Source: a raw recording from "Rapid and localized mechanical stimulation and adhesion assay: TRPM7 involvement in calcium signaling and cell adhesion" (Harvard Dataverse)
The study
The authors built a device that vibrates a soft gel beside a cultured human umbilical vein endothelial cell (HUVEC) and recorded intracellular calcium. One series of recordings varies the gel coating, and so adhesion; another compares siRNA against the channel TRPM7 with non-targeting siRNA.

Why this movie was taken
It is one recording of many in the coating series, in the fully coated control condition (label NORMAL: 20 kPa polyacrylamide, crosslinker-activated, full fibronectin, no siRNA), dish 1, cell 1. It was not selected for what it shows. Left: DIC. Right: same field, YPet/ECFP ratio of the Cameleon calcium sensor (higher = more calcium), log colours: blue 1.5 or less, cyan 2.0, green 2.7, yellow 3.7, red 5 or more. Brightness follows sensor fluorescence; colour in dim areas is unreliable. Widefield, 40x, 37 °C; pixel about 0.4 µm (inferred). There are 25 unevenly spaced frames over 655 s: 1-5 are baseline, every 30 s (0-120 s); 6-14 are about 6-10 s apart (251-325 s); 15-25 are every 30 s. The stimulus (about 207 Hz, probe about 6 µm from the cell edge) falls in the unfilmed gap between frames 5 and 6; its exact time and the probe position are not logged. Channels were smoothed, background-subtracted and aligned; no bleach or drift correction.

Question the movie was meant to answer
Does the calcium ratio in the cell change after the gel is vibrated, and if so when, where and for how long?

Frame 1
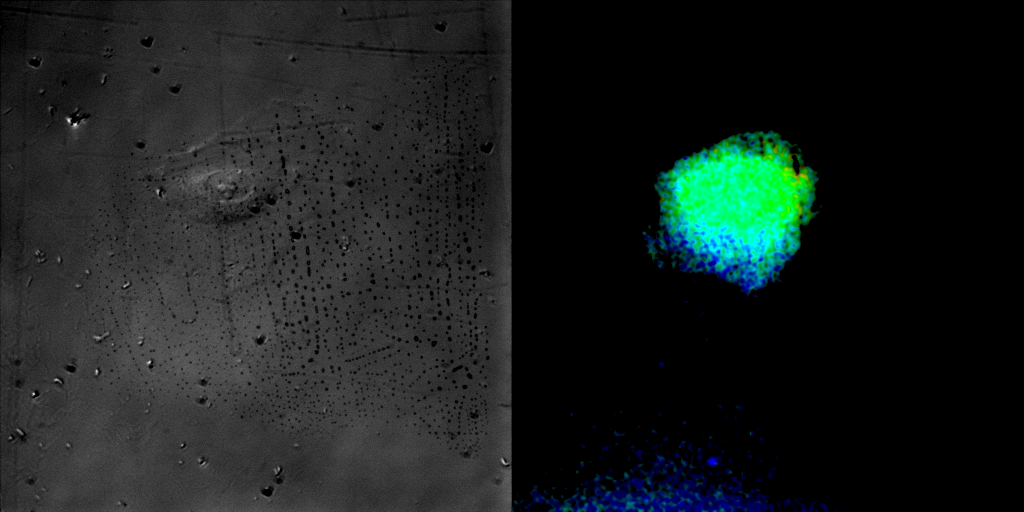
This is a single, isolated endothelial cell from the lining of an umbilical vein, spread on a soft gel whose fibronectin its integrins can grip. Integrins link the matrix to the actomyosin cytoskeleton, so movement of the gel can pull on the cell and its membrane. Endothelial cells normally hold cytosolic calcium near 100 nM, with pumps exporting it or returning it to the ER. Mechanical force can open channels, with TRPM7 the candidate in this study, and the entering calcium can be amplified by IP3-receptor release from the ER. Cameleon reports this because calcium-bound calmodulin folds onto its partner peptide, bringing ECFP and YPet closer and raising the FRET ratio. The coming vibration asks whether force through these adhesions is enough to trigger such a signal.

For now the cell is unstimulated. It is flattened, with a nucleus and nucleoli visible in DIC and thin margins, which suggests good attachment. The ratio is about 2.2–2.7 across the thick cell body, with no focal hotspot there, consistent with rest, although one frame cannot show stability and the ratio is not calibrated to concentration. Lower values along one margin and higher ones along the opposite edge lie where the cell is thin and sensor signal weak, so I would not read them as a calcium gradient.

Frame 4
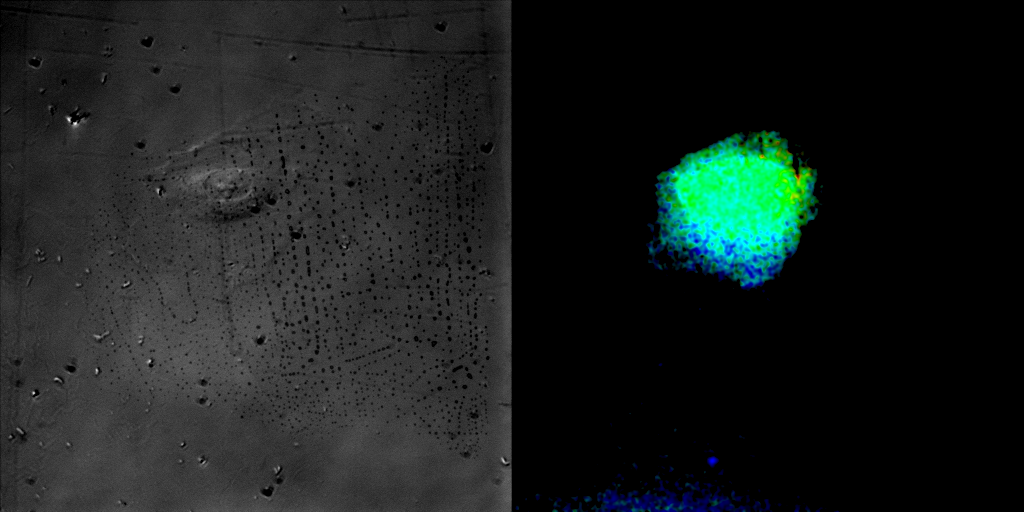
The cell holds its resting calcium: entry and leak into the cytosol are apparently being matched by plasma-membrane and ER pumps, with no sign of a spontaneous spike or wave. Across these four baseline frames (the last at about 90 s by the acquisition schedule), the ratio over the thick cell body stays near 2.2–2.6. It drops about 3% after the first frame and then levels off, a step too small and too isolated to assign to calcium, noise or the sensor.

The low and high margins keep their places while their speckle changes from frame to frame, supporting the earlier caution about reading them as a gradient.

The cell is not mechanically still, however. Its thin margin on the low-reading flank draws in by about 1 µm in 90 s, in DIC and in the sensor footprint, while the nucleus stays in place. Probably actomyosin tension is outpacing adhesion and actin assembly there, as at the trailing edge of a crawling cell. It happens at resting calcium.

The steady ratio makes a large later rise easier to separate from ongoing oscillation, although sampling every 30 s could miss a brief transient, and other endothelial cells can fire spontaneously at longer intervals.

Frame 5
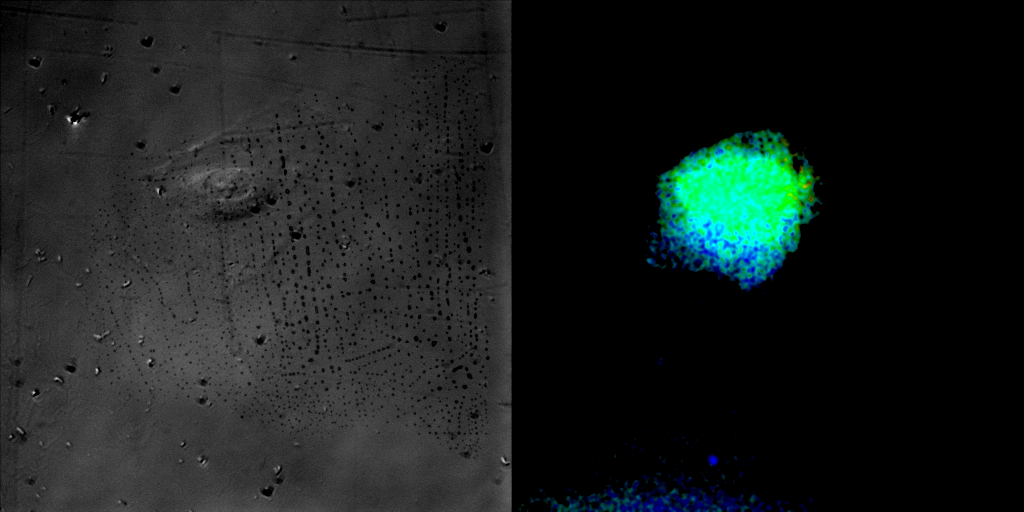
The cell reaches the end of its baseline still at resting calcium: entry and removal remain in balance, with no spike, wave or local release site. This is the last frame before the vibration, at about 120 s by the acquisition schedule. The ratio over the thick cell body is about 2.2–2.4, slightly below the previous frame.

The baseline has slipped by about 4% in all, in two small steps rather than a steady slide. Bleaching of the YPet acceptor could lower the ratio, but three other fully coated cells recorded on the same schedule hold theirs within about 2%, so a slight real easing of calcium is at least as plausible. Either way the change runs downward, so it could not by itself mimic a rise after the stimulus, though it could hide a small one.

The low-flank margin keeps withdrawing, now about 2 µm in from its starting line, roughly 1 µm per minute. The cell therefore goes into the vibration spread and attached, but already pulling one edge in, and any later retraction there has to be judged against this.

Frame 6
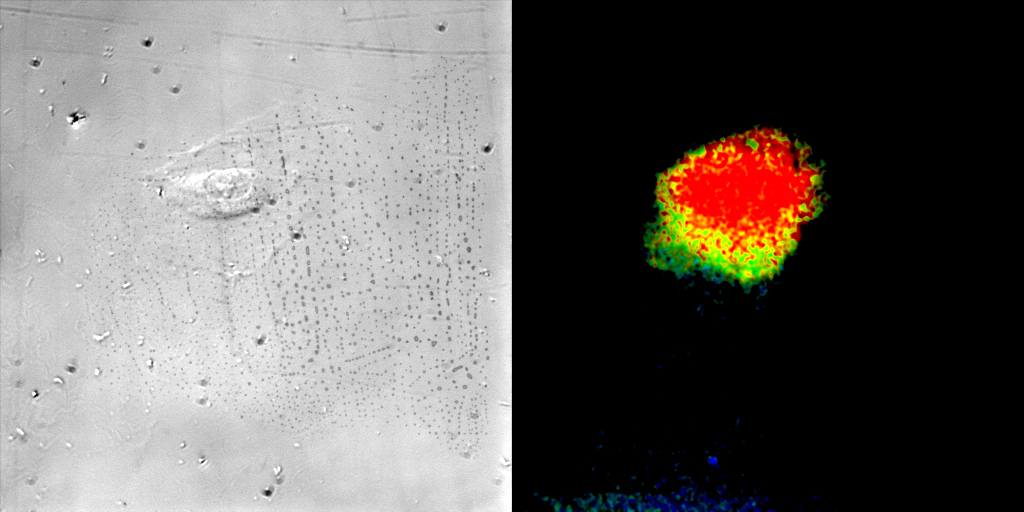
The cell's cytosolic calcium is now high throughout, the response expected if force through the gel opened a calcium pathway. By the acquisition schedule this is about 251 s, after the vibration. The Cameleon ratio over the thick body has gone from about 2.2–2.4 to 5 or more, far beyond the baseline drift and opposite to it. The fluorescent spot outside the cell stays low, arguing against a simple shift in acquisition.

Probably, entry through force-sensitive channels, possibly TRPM7, was amplified by IP3-receptor release. In HUVECs vibrated with an earlier version of this device, whole-cell rises were suppressed by removing external calcium or blocking stretch-activated channels, and were mostly confined near the probe when ER stores or phospholipase C were blocked (PMC3203865). ATP released by the disturbed cell or brief membrane damage could do the same. The roughly 130 s gap hides the onset, and the top of the scale hides peak and origin. The weak margin also rises, to about 3–4, but remains lower, so its offset does not reveal a wave direction.

The low-flank margin lies about 2 µm further in than at 120 s, with thin strands, probably retraction fibres, now stretching outside it. Retraction was already running at a similar pace before the stimulus, so this step need not be a calcium effect. The nucleus holds its place and the cell stays spread.

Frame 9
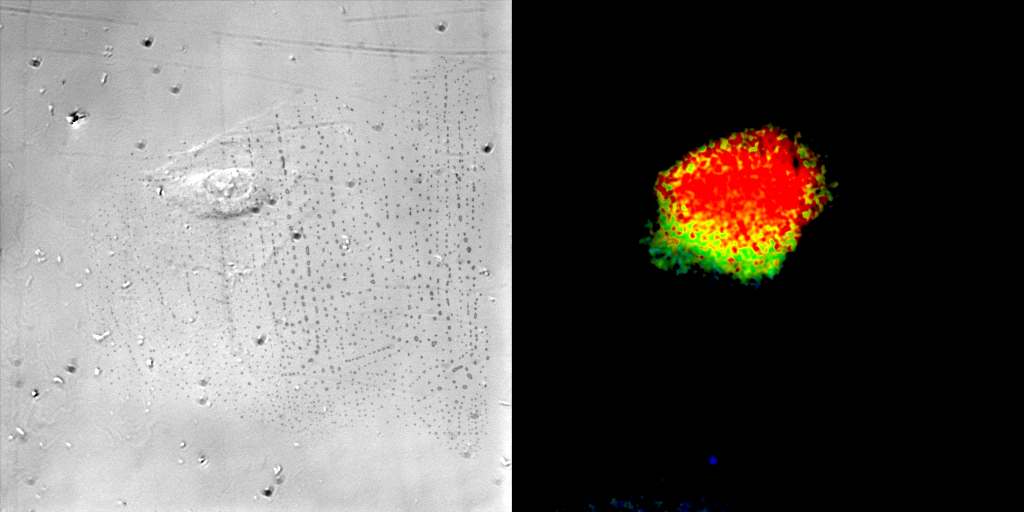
The cell passes its highest measured calcium and starts to clear it. At about 257 s by the acquisition schedule some four fifths of the thick body is at the top of the scale, more than in the first post-stimulus frame. By 276 s only about half is, and the lower body has slipped to roughly 4.5 while the nuclear region remains at 5 or more. Removal has therefore begun to overtake supply within about 20 s of the fullest frame. Continued entry, through force-sensitive or store-operated channels, probably still offsets much of what the pumps and mitochondria remove, though slow clearance of a large earlier release could look similar.

The fall shows first in the lower body, but that region also read lowest at rest and drops below the cap soonest, so it does not show faster pumping there. The capped scale could also hide an earlier fall above 5.

No wave or oscillation crosses the cell. The sensor remains inside, arguing against a large, unrepaired membrane tear but not a brief one: laser wounds in cultured cancer cells close in about 6 s (PMC7895973). The nucleus stays put, and the low-flank margin creeps inward by about half a micrometre.

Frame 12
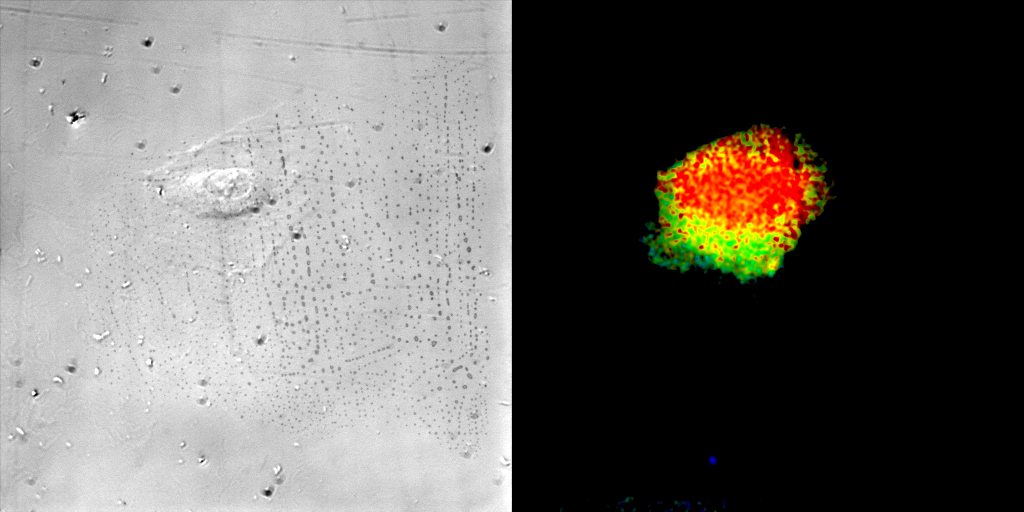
The cell keeps clearing its calcium, though slowly. Over roughly 30 s of schedule time, the Cameleon ratio across the thick body, including the nuclear region, slips from about half capped to a mixture mostly of 4.3–4.8, with about a fifth still at 5 or more. The fall builds over successive frames and is clearest in the lower body, so it strengthens the earlier sign of recovery.

Plasma-membrane and ER calcium pumps, with mitochondrial uptake, are probably slightly outpacing entry and release. The ratio remains near twice baseline, so some supply probably continues, perhaps through store-operated or still-open force-sensitive channels. Bleaching under the denser sampling should add little, because another fully coated cell sampled this densely changed its resting ratio by only about 2%.

The side of the body away from the tapered end stays capped longest. That might mean a higher peak or slower removal there, but the same edge read high at rest, so it does not locate the entry site. The low-flank margin continues its slow inward creep, and a small bead has formed beside the strands it left, probably membrane on a retraction fibre. High calcium has not turned this creep into a collapse of the cell.

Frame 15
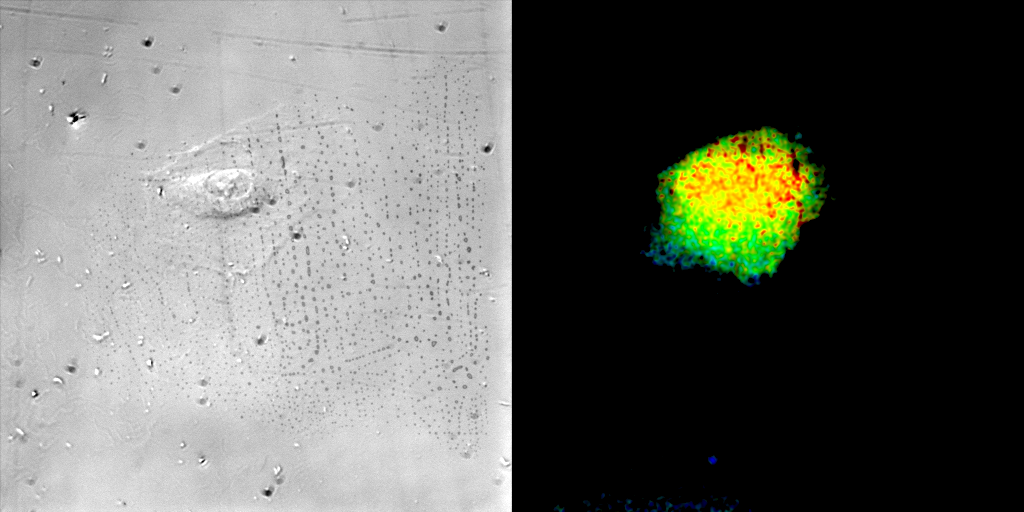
The cell is now clearing calcium steadily, with removal ahead of supply throughout the cell. Over about 50 s of schedule time, the Cameleon ratio over the thick body falls from about 4.3–4.8, with a fifth capped, to about 3.6–4.0, and it drops in every frame. Per second the fall is fastest at the start, about 0.03, and has eased to about 0.01 by the last 30 s step, so clearance slows as calcium comes down. This fall is well beyond the small baseline drift, so bleaching is unlikely to explain most of it.

Plasma-membrane and ER pumps are probably returning calcium as channel activity and ER release wane. The body remains well above its resting 2.2–2.4, so this is a slow decay, perhaps prolonged by residual entry.

The whole body falls together, without a travelling front or a new spike. The lower margin reads lowest and the opposite edge keeps scattered capped values, repeating their resting offsets. The low-flank margin is now about 1 µm further in than in the first post-stimulus frame. That is roughly 0.6 µm per minute, slower than before the vibration, so high calcium has not visibly sped the retraction.

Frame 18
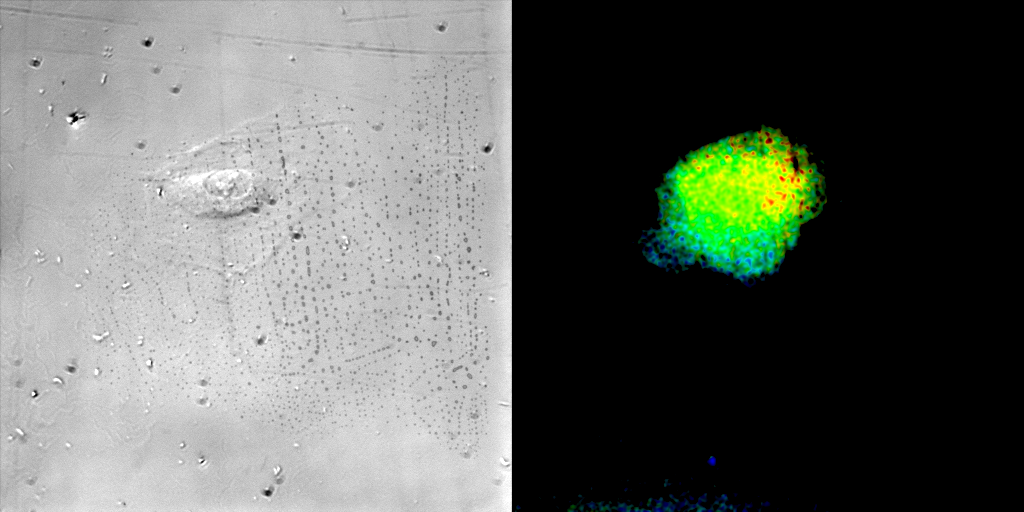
The cell keeps bringing its calcium down, smoothly and throughout, but has not yet reached rest. Over about 90 s of schedule time, the Cameleon ratio in the nuclear region and thick body falls from about 3.6–4.0 to roughly 3.0–3.5, a little lower in each frame. These frames are evenly spaced, and the steps shrink from about 0.24 to 0.14, with no second rise. Plasma-membrane and ER pumps are probably still outpacing a shrinking supply. The signal has now outlasted the first post-stimulus frame by more than three minutes, so residual entry probably slows recovery. The ratio is not linear with calcium, however, and a sensor close to saturation would have hidden an earlier, steeper fall.

The lower body reads about 2.2–2.7 and the opposite edge stays highest, repeating the resting offsets, so neither clearly shows faster pumping or local entry. The nucleus holds its place. The low-flank margin has nearly stopped, moving in by only about 0.3 µm in 90 s, so the cell recovers while still spread.

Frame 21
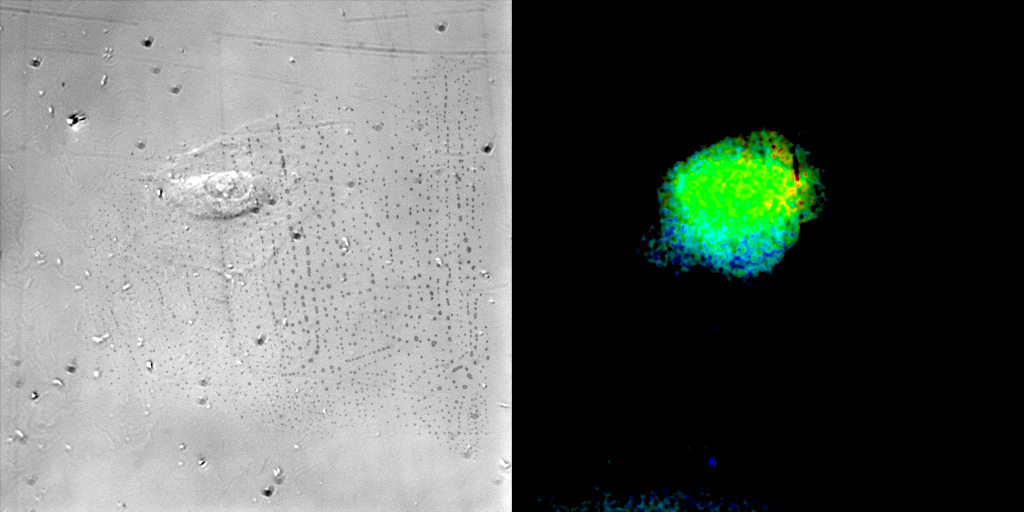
The cell has brought its calcium most of the way back to rest and is still removing it. Over about 90 s of schedule time, the Cameleon ratio over the nuclear region and thick body eases from roughly 3.0–3.5 to about 2.7–3.0, against 2.2–2.4 at baseline, with no second spike or wave.

The ratio falls less than over the previous 90 s, but its excess over baseline again shrinks by about two fifths, a half-time near two minutes. That is what pumps would do if they removed calcium in proportion to what remains, with little new supply. A small residual entry through store-operated or force-sensitive channels could still be stretching the tail. The estimate is rough, because the ratio is not linear with calcium and any bleaching would make recovery look more complete.

The persistently low flank now reads near 2, but its resting offset and dim sensor signal prevent calling it recovered first. Its margin draws in by roughly another half micrometre while the nucleus stays put, so slow local withdrawal continues as calcium falls, without detachment.

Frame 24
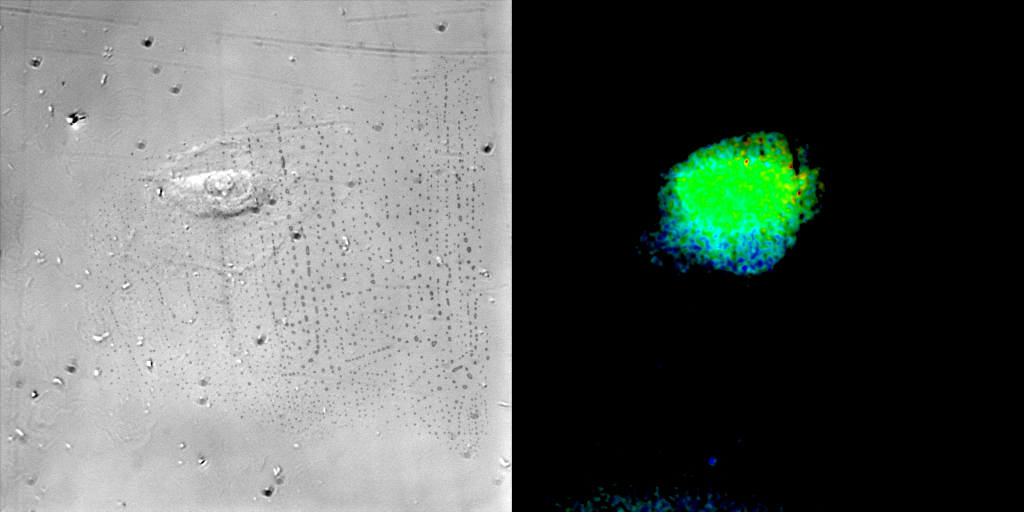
The cell is close to resting calcium and still drifting down, so removal now only slightly exceeds entry and leak. Over about 90 s of schedule time, to roughly 625 s, the Cameleon ratio over the nuclear region and thick body eases from about 2.7–3.0 to 2.5–2.7, still above the baseline 2.2–2.4. The steps are now little larger than the speckle. A slightly higher patch near the high-reading edge fades, returns and fades again, so I would treat it as noise rather than renewed entry.

The flattening fits the same proportional decay as before, with the excess again down by a little over a third, so no new supply is needed to explain it. Weak store-operated entry refilling the ER could still hold the ratio up, and bleaching could hide a slightly larger remaining elevation.

The low-flank margin has almost settled, and a small ruffle has appeared at its corner, so the edge remains active. The cell has shown one broad, cell-wide rise lasting at least six minutes after it was first seen, without visible oscillation. Its continued spreading and near-complete recovery argue against lasting membrane damage, but do not identify the channel or prove vibration was the cause.

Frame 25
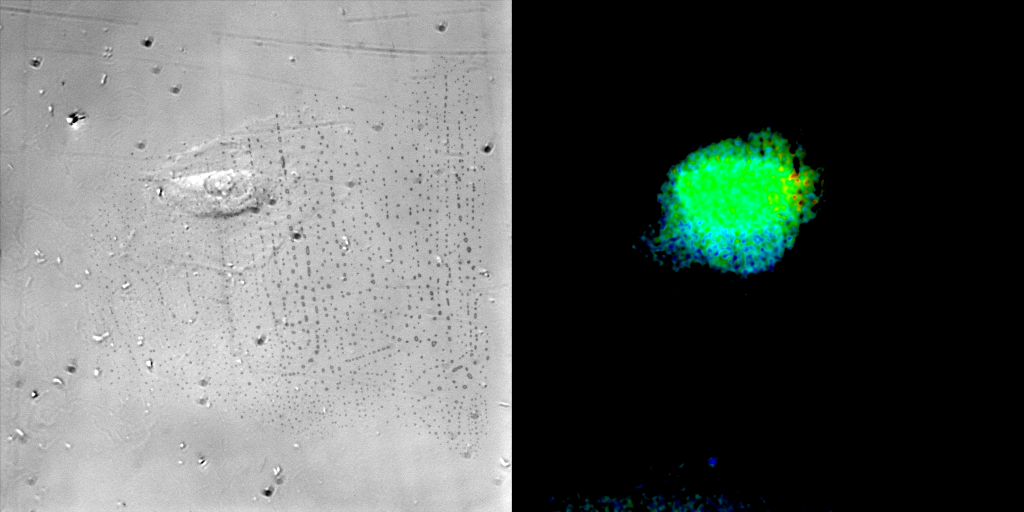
The cell ends the recording almost back at resting calcium, with pumping nearly balanced against entry and leak again. In this last 30 s step, the Cameleon ratio over the nuclear region and thick body eases to about 2.4–2.6, overlapping the upper part of its baseline but still about 10% above it in the middle of the range. The step is slightly larger than the two before it, so the decay has not yet ended, and I would call recovery near-complete rather than complete. The edge that read high at rest shows a few more high values, but its signal is weak and nothing spreads inward, so this is not convincing renewed entry.

The calcium stores have probably largely refilled, though the cytosolic sensor cannot show that. The nucleus remains in place, while the low-flank margin ends about 6 µm inside its starting line, most of that withdrawal having come before or during the unfilmed gap. What is still missing is the calcium rise itself: its onset, starting point and delay after vibration all lie in that gap, and one cell without a sham stimulus cannot establish the cause.

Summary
A single HUVEC, spread on fully fibronectin-coated gel, keeps cytosolic calcium low because pumps balance entry and ER leak. Force through its integrin adhesions can open channels, and ER release can amplify the entry. From 0 to 120 s the cell rested, with a Cameleon ratio of about 2.1–2.6 over the thick body. At about 251 s, in the first frame after the unfilmed stimulus, calcium was already high throughout, with the ratio at or above the scale limit of 5. It was most fully capped at 257 s and was falling by 267–276 s. The ratio was about 3.6–4.0 by 355 s, 3.0–3.5 by 445 s, 2.7–3.0 by 535 s and 2.4–2.6 at 655 s, overlapping baseline. Plasma-membrane and ER pumps probably did this against a shrinking supply. The cell showed no second spike or travelling wave. Its nucleus stayed in place, but one thin margin withdrew by about 6 µm, starting before the stimulus and slowing afterwards. (Times follow the acquisition schedule, so some differ from the frame labels.)

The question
Yes, the calcium ratio changed: it at least doubled after the stimulus period. Frames 1–5 establish rest, frame 6 shows the rise and frames 8–25 show recovery. The rise involved the whole visible cell, including the nuclear region. It lasted at least six minutes after it was first seen, with near-complete recovery by 655 s.

The movie answers this partly. Whether calcium changed, and how it recovered, are clear. Onset, starting point and delay are lost between 120 and 251 s, and the true peak is hidden by the scale. One cell without a sham stimulus cannot prove that vibration caused the rise, nor does this recording test adhesion or TRPM7. This response was also unusually large: in three other fully coated cells of the dataset the filmed rise was stronger at one end and was over within about a minute. Whole-cell rises are nevertheless common in HUVECs with an earlier version of the device, at 80% of cells (PMC3203865).

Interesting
1. The excess ratio halved about every two minutes between 355 and 535 s, without oscillation. Residual store-operated entry could be slowing recovery, or the pumps could simply be slow. I am confident of the smooth decay, but not of its cause. Removing external calcium or blocking Orai channels just after the rise would separate these.

2. The nuclear region rose and fell with the rest of the cell. Nuclear calcium could carry the stimulus to gene expression, but widefield light from cytoplasm above and below makes this uncertain. Confocal imaging with nucleus-targeted and nucleus-excluded sensors would test it.

3. The cell retracted one margin, but not in step with calcium. The low-reading flank drew in at about 1 µm per minute at rest, about 0.6 µm per minute while calcium was high and about 0.3 µm per minute during recovery, leaving thin strands and a bead outside it. Calcium can activate myosin through myosin light-chain kinase, yet no speeding-up is visible. Ordinary trailing-edge withdrawal seems likelier, and a sudden stretch can also lower traction in adherent cells (PMC2675060). I am confident of the retraction, but not of its cause. Traction microscopy with a membrane marker, with and without vibration and myosin inhibition, would test this.

